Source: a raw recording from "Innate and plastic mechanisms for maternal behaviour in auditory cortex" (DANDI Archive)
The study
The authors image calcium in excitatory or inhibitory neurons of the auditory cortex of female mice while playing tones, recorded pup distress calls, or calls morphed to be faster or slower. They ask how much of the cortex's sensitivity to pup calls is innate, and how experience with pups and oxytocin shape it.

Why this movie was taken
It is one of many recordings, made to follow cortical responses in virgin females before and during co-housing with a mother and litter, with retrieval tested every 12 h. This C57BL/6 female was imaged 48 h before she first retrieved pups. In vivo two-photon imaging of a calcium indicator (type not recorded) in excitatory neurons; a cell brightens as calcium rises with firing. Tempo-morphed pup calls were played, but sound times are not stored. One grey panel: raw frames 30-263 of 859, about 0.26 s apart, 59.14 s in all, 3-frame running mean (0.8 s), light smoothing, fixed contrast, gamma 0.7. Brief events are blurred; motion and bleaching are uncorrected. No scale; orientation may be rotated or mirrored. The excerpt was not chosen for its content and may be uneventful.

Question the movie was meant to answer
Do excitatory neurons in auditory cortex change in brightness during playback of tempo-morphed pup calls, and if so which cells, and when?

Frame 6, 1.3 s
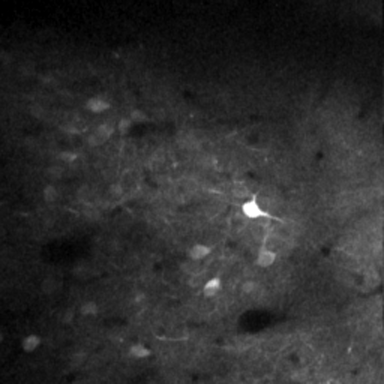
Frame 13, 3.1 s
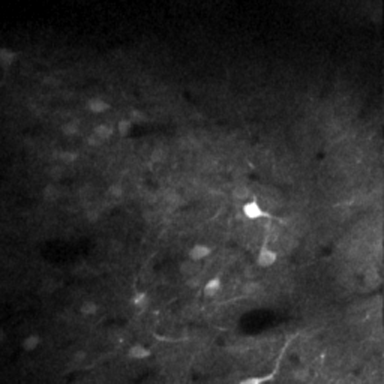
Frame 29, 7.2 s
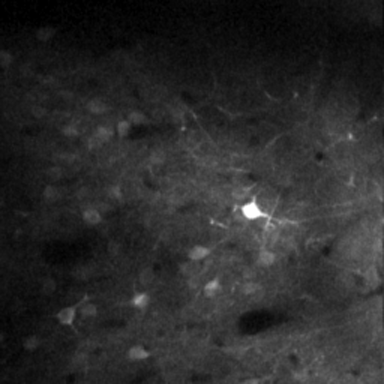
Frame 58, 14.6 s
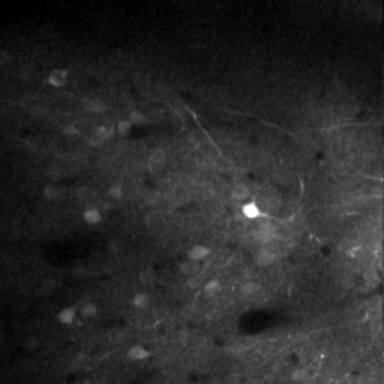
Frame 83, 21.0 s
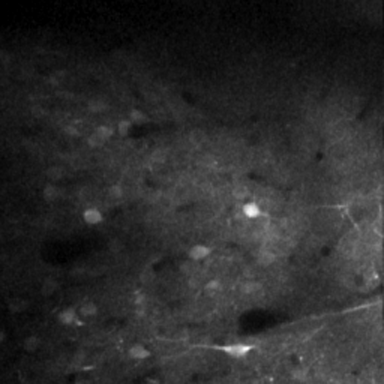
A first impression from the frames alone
A possible distal dendrite is active without its soma, and once before it. Seen: the hooked process is lit at 1.3-3.3 s while the soma beneath the gap is not visible. At 18.4 s it is bright again with the soma still dark. By 20.2-21.0 s it fades as the soma rises. At 37-39 s hook, leftward process and soma brighten together, and the hook looks nearly continuous with that process, with a small step or gap between them. Known: distal dendrites can generate local calcium events that need not trigger somatic spikes. Inference: if the hook is this cell's distal dendrite, it is locally active twice without an obvious somatic transient, and the 18.4 s event leads the burst. That would be an exception to the notes' rule that dendrites follow their soma. Alternatively the hook is an axon or dendrite of another cell, possibly one that provides input. The notes do not link these episodes.

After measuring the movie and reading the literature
Hooked fibre probably belongs to another nerve cell
A curved nerve fibre that seemed to be a neuron's own branch firing without its cell body brightened nine times in two recordings, only once together with a rise in that cell body, and each time with a separate fibre spot, so it probably belongs to a different neuron.

What could not be tested comes first. There is no z-stack, fill or full raw recording here, so which cell owns the hook is inferred. Everything below concerns one hook and one neuron in one mouse.

The sighting is correct. The hook brightens 20-25 quiet SD at 2.0 s and 18.7 s while the soma and its leftward process stay dark; the soma starts near 20.2 s; at 37-39 s all three rise together.

The ownership is what fails. Across two recordings of the same field there are nine hook events, and the soma rises with one. Of four soma bursts, one has a hook rise; another with nearly the same signal in the proximal process (0.192 against 0.203) has only 0.018 in the hook. In that burst the bright process can be seen bending down-left and not entering the hook. The hook instead follows separate pieces: a spot at (121,340) in nine of nine events, (216,214) in eight and (150,258) in seven. With soma bursts removed, pieces picked automatically in one movie were tested in the other: six of seven, and two of two in reverse, beat the active-pixel null. Three pieces explain 86-89% of hook variance, and the proximal process adds 0.2 points.

Several measurements go the other way. The coactive burst is real, and in the main movie it lifts the hook-process correlation to 0.53. A faint hook signal persists in two other soma bursts (about 0.02). The soma was still elevated in four other hook events, and its ROI rose just before one of them. The star-shaped neighbour's rise follows the hook in the main movie (r=0.62) but not in the second (0.05), so the owner stays unnamed.

The lead at 18.4 s is one event. Its test gives p=0.025 in the main movie on two bursts, and p=0.73 in the second.

Processing: projecting a thick optical section into one plane can make two cells look continuous, which is my explanation of the appearance. The 0.8 s running mean blurs onsets and could hide short lags, but cannot make a roughly 2.6 s lead or the dissociations. Fixed contrast clips some soma pixels, not the hook. A 59 s excerpt leaves few events.

I infer a neurite of another cell (about 85%); its type and cause are untested. PMC6974354, which I opened, names overlapping neurites as a source of false local dendritic signals. Nothing general is left as new. The source paper was not readable; its record does not mention dendrites.

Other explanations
Local distal-dendrite events of the horizontal neuron (the reader's reading), about 8%. For: alignment, one coactive burst of four, faint residual signals. Against: the partner pieces, one of them about 130 px away; no rise of the proximal process in 8 of 9 hook events; a similar proximal burst without the hook. It would need a large subtree that fires alone and is rarely invaded.
The star-shaped neuron at (140,299) as owner of the hook: a named sub-case of the best explanation, not supported. For: its rise correlates with the hook in main (r=0.62, none of the circular shifts reach it), and its apical process lies near (150,258). Against: r=0.05, p=0.23 in rec_15980710; it rises with 3 of 9 hook events, one of them weakly, and fell at frame 74. Earlier plain correlations were -0.18 and -0.30, but these under-rate a slowly decaying soma.
The hook drives or predicts the soma, about 4%. For: one lead of about 10 frames (2.6 s), and main r=0.36-0.39, shift p=0.025-0.035, resting on two soma bursts. Against: rec_15980710 r=-0.07 and -0.13, p=0.73 and 0.90. Shared sound drive cannot be tested because sound times are not stored.
Motion, focus, display or noise artefact, about 3%. Against: 20-25 SD, stable focus index, same shape in a second recording.

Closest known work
Nearest opened: PMC6974354 (passages read), layer 5 neurons in V1. Almost all tuft events are also seen in the soma, about 40% of somatic events attenuate towards the tuft, and branch-specific transients are under 3%. It warns that axons or dendrites of other labelled cells can produce apparent local dendritic signals and excludes overlapping dendrites. Same: the exact pitfall. Differs: sparse labelling, reconstructed cells, another area.
PMC6664352 (passages read): review; apparent branch-specific signals can be misread when other compartments are unseen.
PMC9233502 (abstract only): tuft and basal dendrites of layer 2/3 cells in auditory cortex after fear conditioning.
Left as new: nothing general; only this example.

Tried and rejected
First registration of the other movies gave NaN correlations and was redone. Kymograph along hook to soma. Lag test: the lead does not repeat. Star-shaped cell as owner: plain correlation, then rise-based test, mixed in main and absent in rec_15980710. Partner pieces were first picked by eye, after both movies' maps had been seen, so selection was redone automatically across movies: one of seven blobs, (163,219), failed at 0.31 against 0.35. Rise of segment (141,313) is weak or absent in 2 of 9 events. Same ROIs in rec_15980705 were not meaningful. rec_15981033 was decoded only.

